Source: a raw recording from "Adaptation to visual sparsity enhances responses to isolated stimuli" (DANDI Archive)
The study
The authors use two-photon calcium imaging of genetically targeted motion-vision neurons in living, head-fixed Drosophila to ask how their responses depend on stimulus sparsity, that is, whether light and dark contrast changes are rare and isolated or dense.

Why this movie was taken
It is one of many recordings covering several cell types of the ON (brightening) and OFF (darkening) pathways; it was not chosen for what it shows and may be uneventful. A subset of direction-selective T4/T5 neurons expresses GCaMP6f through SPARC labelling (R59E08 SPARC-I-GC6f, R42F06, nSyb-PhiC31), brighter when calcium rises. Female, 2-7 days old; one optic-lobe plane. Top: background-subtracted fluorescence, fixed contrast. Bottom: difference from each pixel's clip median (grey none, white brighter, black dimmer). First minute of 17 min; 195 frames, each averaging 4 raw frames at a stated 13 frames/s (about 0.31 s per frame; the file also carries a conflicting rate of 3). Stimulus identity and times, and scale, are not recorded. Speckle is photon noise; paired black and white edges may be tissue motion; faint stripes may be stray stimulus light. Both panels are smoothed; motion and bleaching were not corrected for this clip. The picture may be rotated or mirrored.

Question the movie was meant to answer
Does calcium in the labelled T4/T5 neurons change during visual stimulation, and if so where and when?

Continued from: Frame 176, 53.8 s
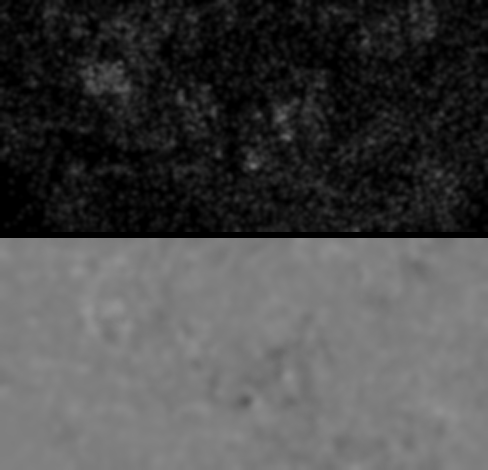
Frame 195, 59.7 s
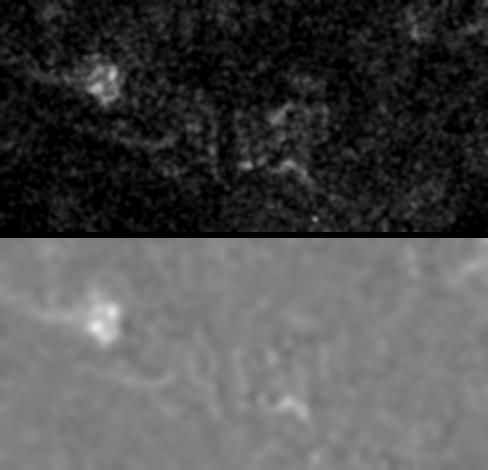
Several labelled neurons respond in turn, most likely through calcium, and the patch of the second arbor rises again at the end. A long thin neurite appears at 55.7 s. A lobed focus nearer that patch then surges about fourfold to a peak at 56.3 s, at the site of the cluster of 11.4 s, halves its added signal by about 56.6 s and rises weakly once more at 57.2 s. Two oblique processes beyond the compact spot follow, the upper brightest at 56.6 s and the lower at 57.2 s, both near rest by 58.8 s. They lie where the oblique processes of 7.7 s lay. A small sideways shift at 57 to 58 s may affect their outlines, but repeated transients of the same neurites fit better than chance refocusing.

The second arbor's patch is dim and diffuse at 58.8 s. By 59.7 s it is a bright lobed ring with a faint neurite joining it, the form it took at 11.1 s rather than the crescent of 23.4 s. An angled process beside the compact spot brightens too. A T4 or T5 terminal responding to preferred motion could do this, and the next second or so of decay would be the test. Photon noise in signal-free tissue rises from about 56 s, so the screen is probably brightening, as during the earlier responses of these neurites; T4 is the likelier type.

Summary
T4 neurons signal the direction of moving brightening, and T5 that of moving darkening (PMC5582866). Preferred motion depolarizes them, calcium enters and GCaMP6f brightens; when drive ends, calcium is cleared and the signal falls. Here, sparsely labelled neurites were mostly near rest, with brief, local surges that rose within a frame or two and typically halved in about 0.3–0.6 s. The first arbor, beside the compact spot, surged at 12.0 s, and distant foci at 13.8 s. The second arbor surged at 23.4 s, a branched neuron near the spot at 24.6 s, a tufted neuron at 34.5 s, and the branched neuron's upper part again at 48.9 s. Weaker responses came at 3.4, 7.7, 10–11.4, 25.5, 35, 45.5, 56–58 and 59.7 s. Several neurites lit up more than once with the same shape. The brain was clearly displaced only from 32.0 to 33.8 s; elsewhere it jittered slightly sideways.

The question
Probably yes. Calcium very probably changes in many of the labelled neurons, because signals rise and decay in place while the rest of the tissue keeps its position and pattern. Only the responses at 32–34 s are badly confounded by movement, and the 59.7 s rise has no decay to test it. Stimulus times are not recorded, but photon noise in signal-free tissue probably tracks stray screen light. It rises at about 7–13, 31–37 and from 56 s, and falls at about 21–26 and 44–50 s. Another fly's T4/T5 recording shows the same time course (smoothed r = 0.96), which points to a shared stimulus protocol. Calcium activity clusters where this level changes (r = 0.73 with the rate of change taken from the other fly; none of 169 time shifts did as well) and is low when it is steady. Visual drive is therefore likely, though inferred. The movie still cannot prove T4 or T5 identity, show direction tuning or reveal any effect of stimulus sparsity.

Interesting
1. The responses fit bright and dark edges crossing the eye in a cycle of about 25 s. Staggered activation of different neurites within each change suits receptive fields crossed in turn, and the order differs between changes, as it would for edges moving in different directions. Confidence is moderate: the light level is inferred from noise. The stimulus log would test it.

2. Some neurites may sort by polarity. The oblique processes (7.7, 56.6 s), the ring (11.1, 59.7 s) and the lobed cluster (11.4, 56.3 s) light up during brightening, as T4 would. The curved neurite (25.5, 45.5 s) and the branched neuron's strongest surges (24.6, 48.9 s) fall in darkening, as T5 would. It is not clean: a weaker copy of the branched neuron appears at 10.5 s, and one edge process appears in both (22.8 and 35.1 s). Each has only two or three events. The remaining 16 minutes would show whether the sorting holds.

3. The second arbor's patch shows two forms: a crescent at 3.4 and 23.4 s, and a ring with a neurite at 11.1 and 59.7 s. Two overlapping neurons of different type could explain this. Confidence is low; a volume scan or a calcium-insensitive reference would separate them.

